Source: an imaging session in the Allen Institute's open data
# Inhibitory cells of visual cortex signal the changes a mouse lets pass

This mouse could earn water by licking whenever one of eight pictures replaced another. In practice it worked mainly for four of them. It licked at 86% of changes to those four and at 19% of changes to the rest, and one picture drew a single response in 37 chances. The inhibitory neurons of its primary visual cortex had no such blind spot. Their joint activity marked 95% of the changes that the mouse missed.

The mouse was also a hard runner that stopped dead to drink, and its halts exposed two more features of the circuit. A band of large inhibitory cells, centred about 230 µm deep, dipped at halts and came back as the mouse moved off. A more superficial group stayed depressed after rewards, even while the mouse sprinted, and took about seven seconds to recover halfway.

## The circuit and the experiment

Cortical inhibition comes from several families of cells. Parvalbumin (PV) cells mostly inhibit the bodies of excitatory neurons, and somatostatin (SST) cells their dendrites. VIP cells inhibit SST cells and are inhibited in return. Layer 1 holds further types, including neurogliaform cells. Here all the families carried the same calcium indicator, jGCaMP8s, so they could be watched together but not told apart. Every family name attached to a group below is a guess.

The Allen Institute recording covers 523 cell bodies in eight planes, 39 to 304 µm deep, in a 400 µm wide column of one male mouse nearly five months old. Each plane was imaged about 11 times a second. Activity is given as fluorescence change relative to baseline (ΔF/F), and a "point" is one percentage point of that.

For an hour, natural pictures from the training set flashed for a quarter of a second, with half a second of grey between them. Each picture repeated several times before changing, and 215 of the 4,803 scheduled flashes were left out. Five minutes of grey screen came before and after the task, and a film closed the session. The mouse ran for 89% of the task and averaged 34 cm/s. Picture-driven cells began to brighten about 40 ms after picture onset, with the same timing throughout the hour.

## A missed change still reaches the inhibitory network

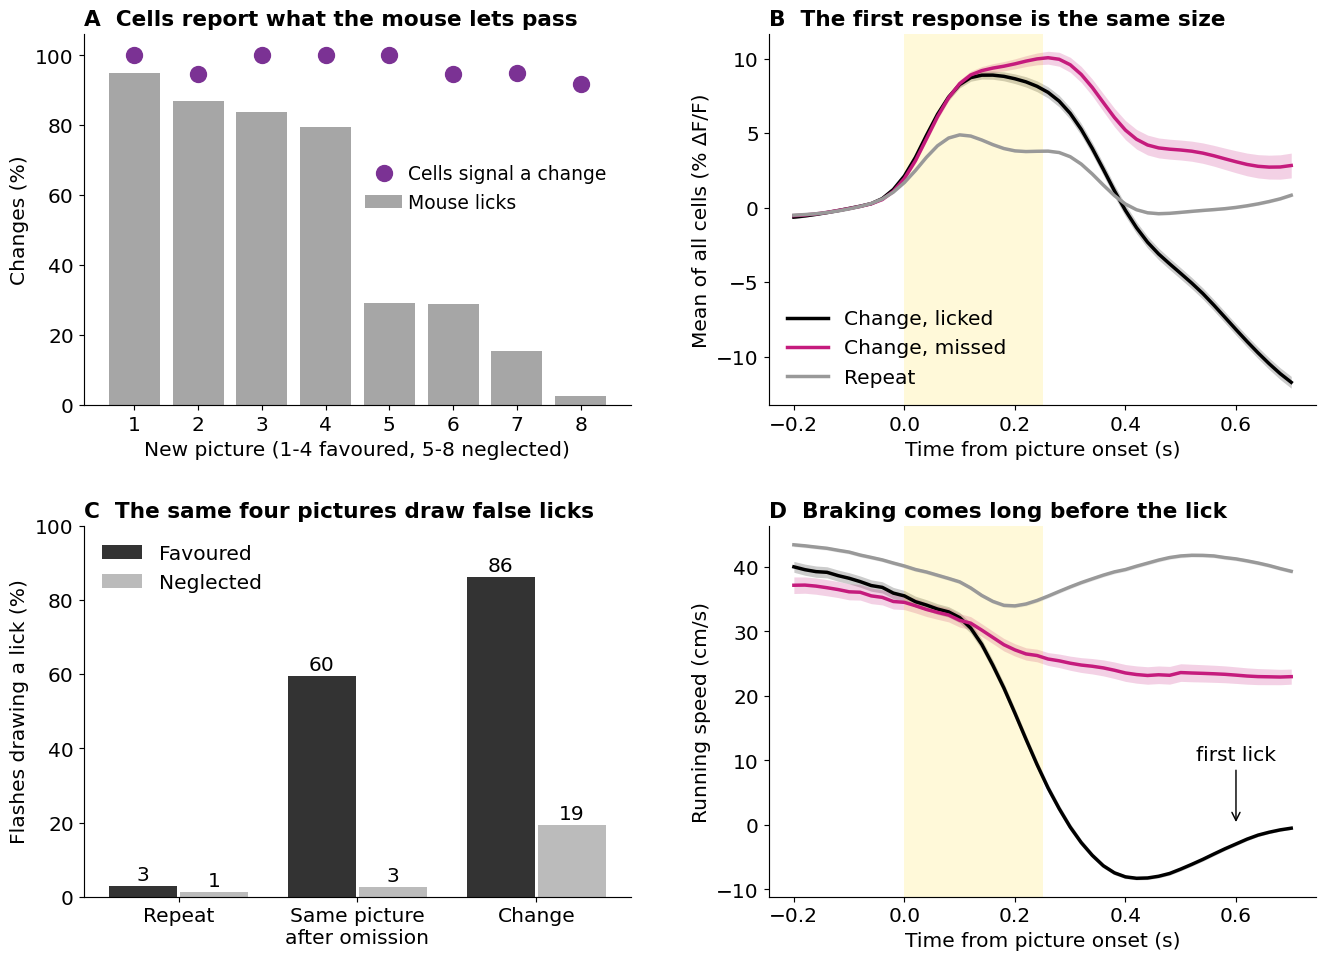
The mouse caught 162 of 308 changes, and the incoming picture largely decided which. Four "favoured" pictures drew licks on 79 to 95% of changes, and four "neglected" ones on 3 to 29% (panel A). The same split held in both halves of the hour, although overall success slid from 64% in the first quarter to 41% in the last. Only 18 of the 146 misses were licks that came one flash late.

The inhibitory population responded twice as strongly to a new picture as to a repeat, 8.9 against 4.5 points in the first quarter second. In 339 cells (65%) the new picture gave a reliably larger response, and in 49 a smaller one. The average response was no weaker when the mouse failed: 9.1 points on misses and 8.7 on hits (panel B).

Single flashes were enough to tell. A weighted sum of the cells, tested on trials it had not been fitted to and set to flag only 2% of repeats, flagged 160 of 162 hits and 139 of 146 misses. It flagged 92% of changes to the picture that the mouse almost never answered. The cells also identified which of the eight pictures had appeared on 99% of changes, whether hit or missed.

Movement does not explain this signal. Running speed alone flagged at most about a fifth of misses, whereas the cells flagged 56 of the 59 misses on which the mouse kept up most of its pace. Subtracting the glow from surrounding fibres, the neuropil, left the result intact.

The likely source is adaptation. Inputs driven by a repeated picture weaken, and a new picture recruits fresh ones. Synaptic depression of this kind reproduces much of mouse behaviour in this task, including some unevenness between pictures (Hu and colleagues, 2021, PLoS Computational Biology). In this mouse, however, the neglected pictures recruited plenty of fresh drive. The failure probably lies in how later circuits use the signal.

## The favoured pictures may share a faint signature

After an omitted flash the same picture returns, so licking earns nothing. Yet, when it had not just been licking, the mouse answered 37 of 62 returns of a favoured picture and only 2 of 73 returns of a neglected one (panel C above). The inhibitory cells treated the two cases much alike: a third to a half of returns in each set looked like a change. The mouse behaved as though it needed both a fresh response and the right kind of picture. Even at ordinary repeats it slowed by 7 cm/s for favoured pictures and 3 for neglected ones.

The cells may carry a trace of this distinction. Eight pictures can be divided into two sets of four in 35 ways. With all cells given equal weight, the mouse's own division ranked at or near the top in how well it grouped similar patterns of inhibitory activity, for changes and for repeats, even allowing for speed and recent reward. But it explained only about 19% of the variation between pictures, where an arbitrary division gives 14%, and it was nearly tied with its closest rival. It slipped to about tenth when strongly fluctuating cells counted for more, and to about eighth in the earliest response to changes.

Favoured pictures also gave a somewhat clearer change signal. A readout fitted only to their changes caught 75% of changes to neglected pictures, whereas one fitted to neglected pictures caught nearly 90% of favoured changes.

One guess is that the four pictures share a visual feature, and that the mouse learned to act on a sudden increase in it. Training could instead have drawn their cortical patterns together. One session cannot separate these accounts, and the pictures themselves were not available for inspection.

## Braking begins long before the lick

The first lick came a median of 0.60 s after a change, but the decision showed much earlier in the legs. On hits the mouse began to brake after about 0.13 s and had stopped the wheel by 0.30 s (panel D above). It also halted on 62% of its 21 misses of favoured pictures and 20% of its misses of neglected ones, against 4% of repeats. Half of these halting misses included a mistimed lick, and the rest look like responses begun and abandoned.

The inhibitory change signal was already forming as braking began. Activity from 40 to 135 ms after onset was enough to flag 84% of hits and 67% of misses. Average activity on hits and misses parted only as the brakes took hold, so most of the later difference probably reflects the action.

Little in the cells foretold the choice. Once the pictures, speed, recent licking and time in the session were allowed for, none of the three cell groups described below differed by much more than 3 points just before hits and misses. Nor did they shift before 33 false licks to ordinary repeats. One result points the other way: for a given picture, the change signal was stronger on hits, by about 12% of the distance between repeats and changes. That margin overlaps the braking and was uncertain in the earliest activity. Fluctuations in this patch of cortex may tip some close decisions, but picture identity mattered far more.

## An omission is the first moment of a grey screen

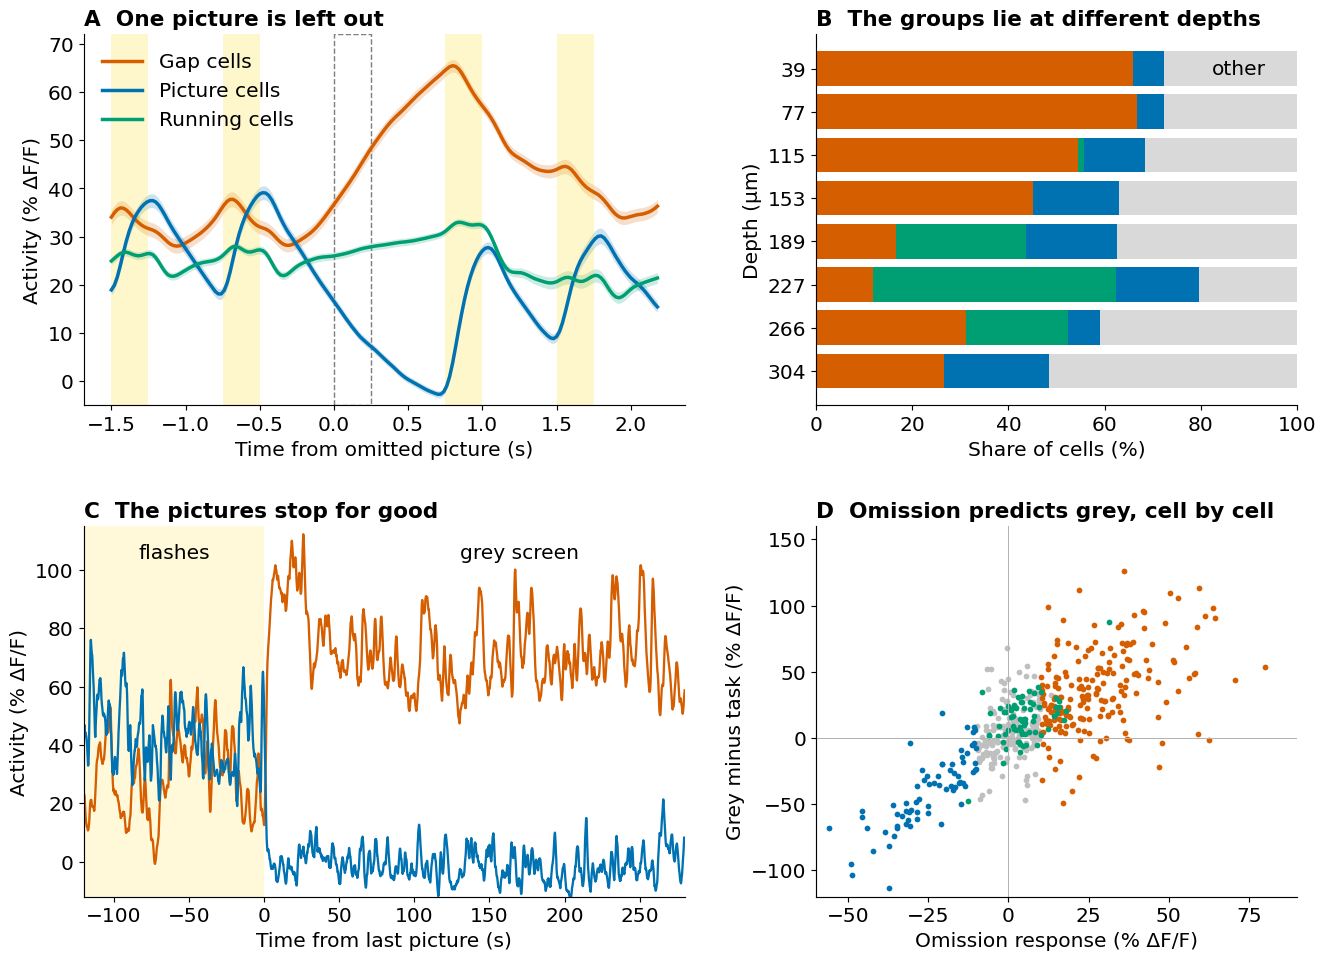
Omissions pulled the population in opposite directions (panel A, where yellow marks the pictures). In 203 "gap cells" (39%), activity rose by more than 10 points, with a median of 25. In 71 "picture cells" (14%), it fell by more than 10 points, also with a median of 25. A third group, the 74 "running cells" of the next section, changed little. These groups are cuts through a continuum, and 175 cells belonged to none.

Gap cells made up 66% of cells at 39 and 77 µm, but only 13% at 189 and 227 µm (panel B). Each picture pushed them down, and they began climbing again about 0.2 s after it vanished. When the next picture failed to come they kept climbing, with no step at the moment it was due. Their average rose on all 127 omissions free of licking, and rose nearly as much when running speed held steady.

The end of the task showed where that climb leads (panel C). Gap cells went from 35% ΔF/F in the last five minutes of flashes to 97% in the first 20 s or so of grey. They were still at 72% more than four minutes later, about the level they reached at the end of a single omission late in the task. Picture cells fell from 40% to zero and stayed there. Across all cells, the response to one omitted flash predicted the response to minutes of grey, with a rank correlation of 0.72 (panel D). It also predicted the difference between the opening grey screen and the start of the task (0.61), so slow drift is not the cause.

VIP cells are known to be suppressed by familiar pictures and to ramp through omissions (Garrett and colleagues, 2020, eLife). Electrical recordings likewise find uninterrupted ramps in visual cortex, with no distinct response at the expected time (Nitzan and Buzsáki, 2025, Science Advances). The simplest reading here is release from inhibition: picture cells, perhaps including SST cells, may hold the gap cells down until grey lets them up. The two groups' unexplained fluctuations were weakly opposed during the task (correlation about −0.2) but not on grey. Gap cells are probably a mixture, because those at 39 µm lie in layer 1, where VIP cells are a minority. Most of their omission response seems to need no prediction, although the overshoot after the last flash leaves room for surprise or arousal.

## A band of large cells follows the halts

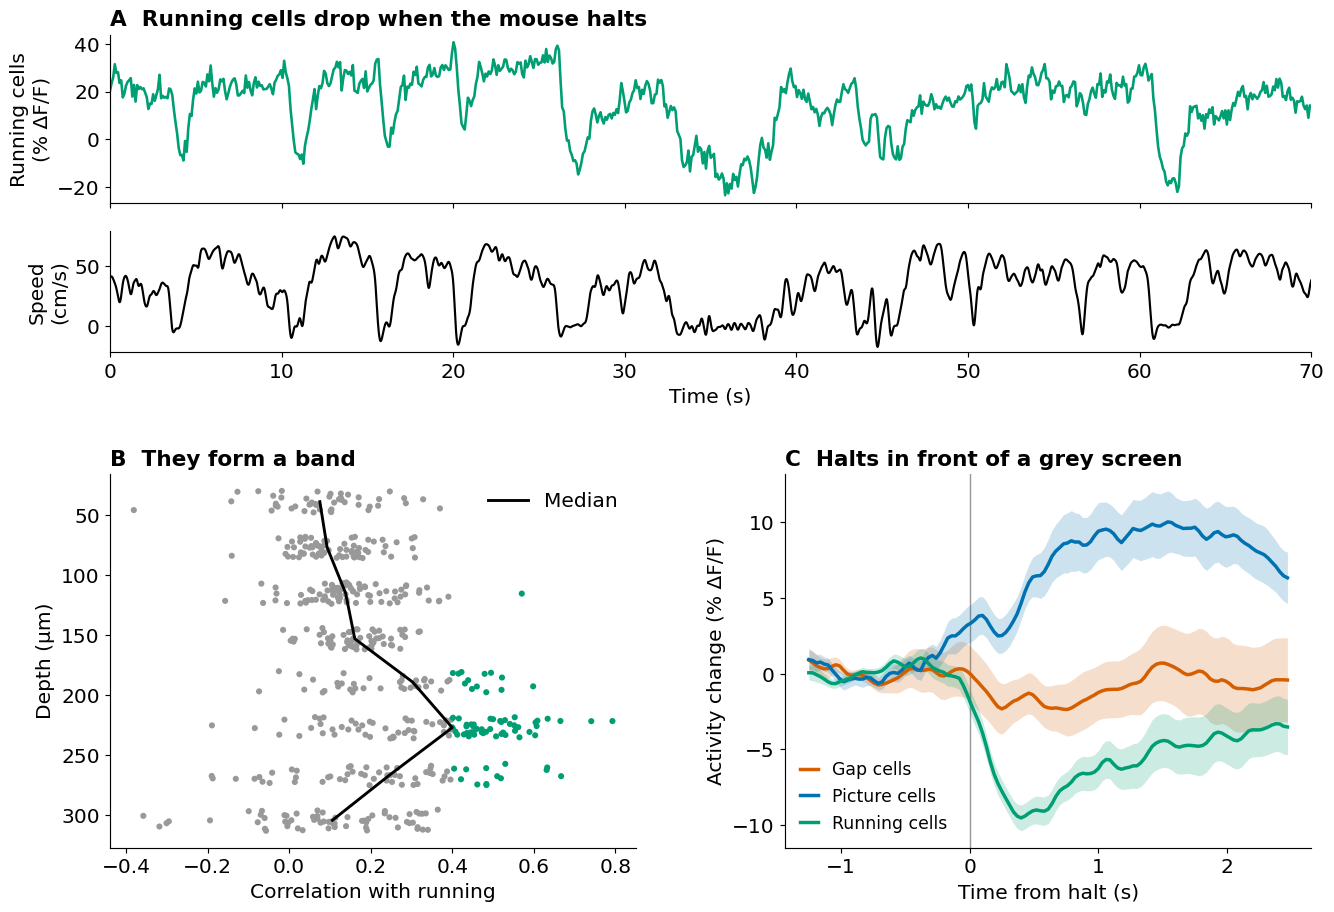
Seventy-four cells followed running, with a correlation above 0.4 where time-shifted records stayed near or below 0.06. Their activity held a plateau while the mouse ran and dropped when it stopped (panel A). They rose with speed up to about 30 cm/s and little beyond, so they mainly distinguished moving from standing. As a group they correlated with running at 0.74. Away from licking, when the mouse seldom stopped, the typical cell managed only 0.2. Their fluorescence trailed the wheel by about a third of a second, a delay that includes the indicator's own.

All but one lay between 189 and 266 µm, at the peak of a gradual rise and fall with depth (panel B). They made up 47 of the 93 cells at 227 µm, one of the 257 cells above the band, and none of the 64 at 304 µm. Their bodies were larger than those of their neighbours in the same planes, 15.8 against 14.1 µm across. Each cell's coupling to running was stable between the two halves of the task (correlation 0.94).

Neither water nor pictures were required. Running cells fell by 14 points at 50 halts without licking. They fell by 9 points at 32 halts in front of the grey screen, where gap cells barely moved and picture cells rose (panel C). They also followed running during the film. The longer halts for drinking produced much deeper falls, of about 35 points, so licking or reward may add to the effect.

A sudden stop can shift the brain under the microscope. During drinking, running cells lost 22% of their light and the neuropil around them 17%, so part of the fall could be optical, although those fibres are inhibitory too. But with the neuropil subtracted, the cells' median correlation with running only slipped from 0.48 to 0.45. At halts on grey they dimmed by 4%, while other cells in their planes averaged under 1%. Brain movement is unlikely to be the whole explanation, though it could not be measured directly.

Large bodies, sustained activity and a place in layer 2/3 suggest PV basket cells, carried by local excitation or by a locomotion signal from elsewhere. If so, inhibition onto excitatory cell bodies in this band relaxes within a fraction of a second of stopping. Published results are mixed. One study found that running activates most PV cells (Pakan and colleagues, 2016, eLife). In another, on a grey screen, PV cells above 300 µm were on average slightly negatively related to speed, and deeper ones positively (Dipoppa and colleagues, 2018, Neuron). The band seen here may be another cell type, or brief halts may differ from long rests.

## After a reward, the gap cells stay down

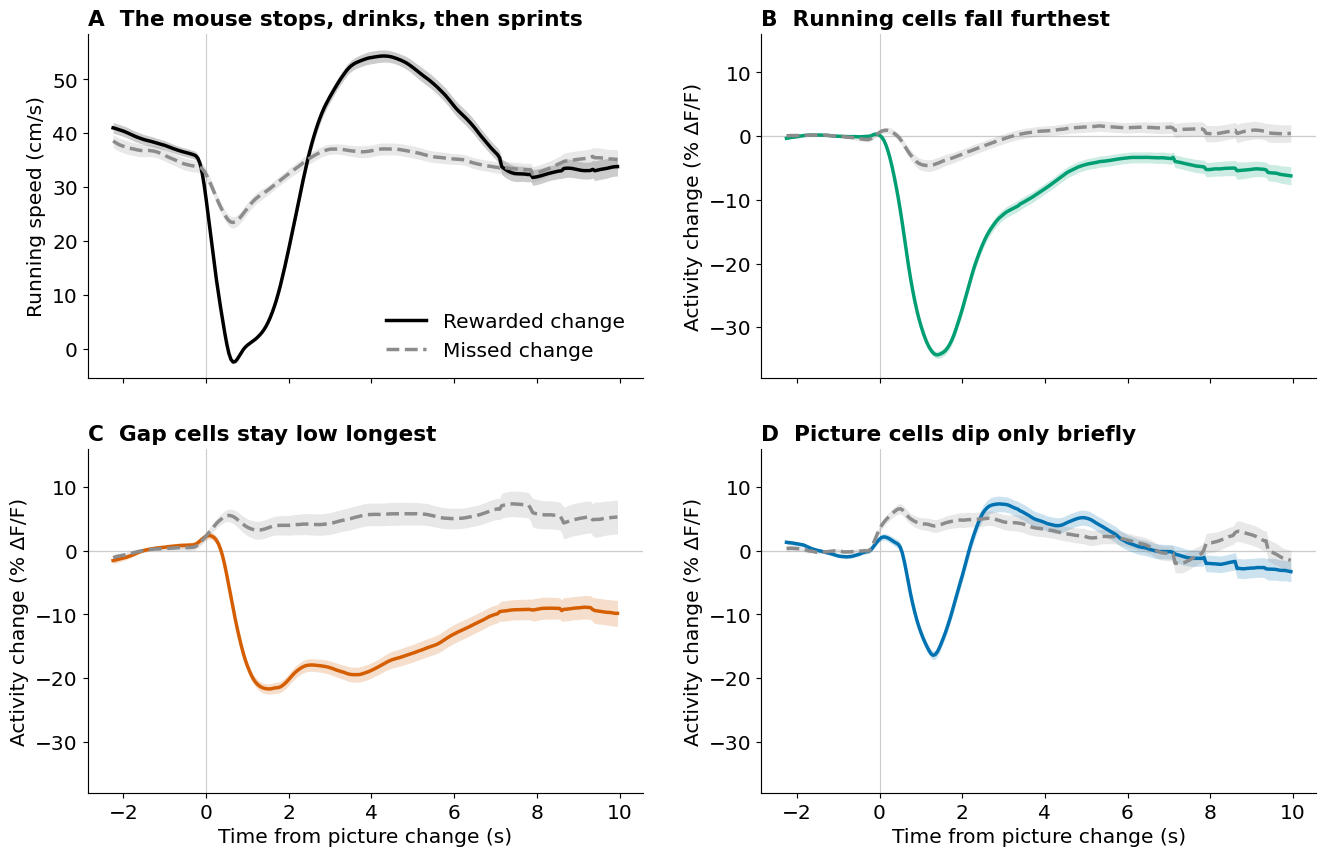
Drinking brought a broad drop in inhibitory activity. Between 0.9 and 1.65 s after a rewarded change, 471 cells (90%) were reliably below their earlier level and only 15 were above it. Ten of those exceptions lay in the shallowest or the deepest plane. The mouse licked for a little over a second and then sprinted away, averaging 53 cm/s from three to five seconds after the change, against 38 cm/s before it.

The groups recovered at very different rates (the curves are smoothed over one flash cycle). Picture cells fell by 16 points and were halfway back 1.9 s after the change. Running cells fell by 34 and were halfway back at 2.5 s. Gap cells fell by 22, took nearly 7 s to get halfway, and were still 9 points down at 9 s. During the sprint, 175 of the 203 gap cells were reliably depressed.

The pictures explain part of this, because gap cells sat about 8 points lower under favoured pictures at any time. Their rise after misses (panel C) comes from switches of a favoured picture to a neglected one. With picture and speed allowed for, they were still 19 points down during the sprint after a favoured picture, and 18 after a neglected one. Unrewarded licking left them 6 points down. Missed changes left them 4 points down for neglected pictures and 11 for favoured ones, which often drew a halt. Reward thus had the largest effect, but reacting without reward had some. The cells remained excitable: an omission about two to four seconds after a reward still raised them by 22 points, against the usual 27.

This is unexpected if many gap cells are VIP cells. Running usually activates VIP cells (Pakan and colleagues, 2016), and reward excites most of them across the cortex during early learning of an auditory task (Szadai and colleagues, 2022, eLife). In this trained mouse only three gap cells rose in the 0.6 s after water arrived. Picture cells overshot during the sprint, but their activity accounted for only about 2 points of the depression. One guess is that a modulatory drive lapses once the reward is collected, though no pupil record was available to test arousal. The depression carried no evident cost: the mouse caught 89% of favoured changes within 9 s of a reward, and 85% of later ones.

## Some cells mark endings, and almost none ignore the screen

Seventy-three cells (14%) gave a distinct upturn in the roughly 0.1 s after a picture vanished. The clearest had two peaks per flash, one for appearance and one for disappearance. In 32 of the 73 the offset response was detectable for only one picture. Offset cells made up about a quarter of those at 153, 189 and 304 µm, and about a tenth or less elsewhere. Excitation from cells sensitive to local brightening or darkening would produce this pattern, since the return to grey is itself a change in contrast. Rebound from inhibition is also possible.

Unresponsive cells were almost absent. In 506 of the 523 cells, activity shifted reliably around the onset of at least one picture, and 484 still did so with the neuropil subtracted. Only two cells showed no response to flashes, changes or omissions, and both followed the film. Overall, 79% of cells repeated their pattern across showings of the film, including 99% of picture cells and 58% of running cells. Such breadth is expected of neurons that pool input from many neighbours. The counts are generous, however. Thousands of flashes reveal tiny effects, the mouse's pace itself rose and fell with each flash, and wholly silent cells may never have been detected.

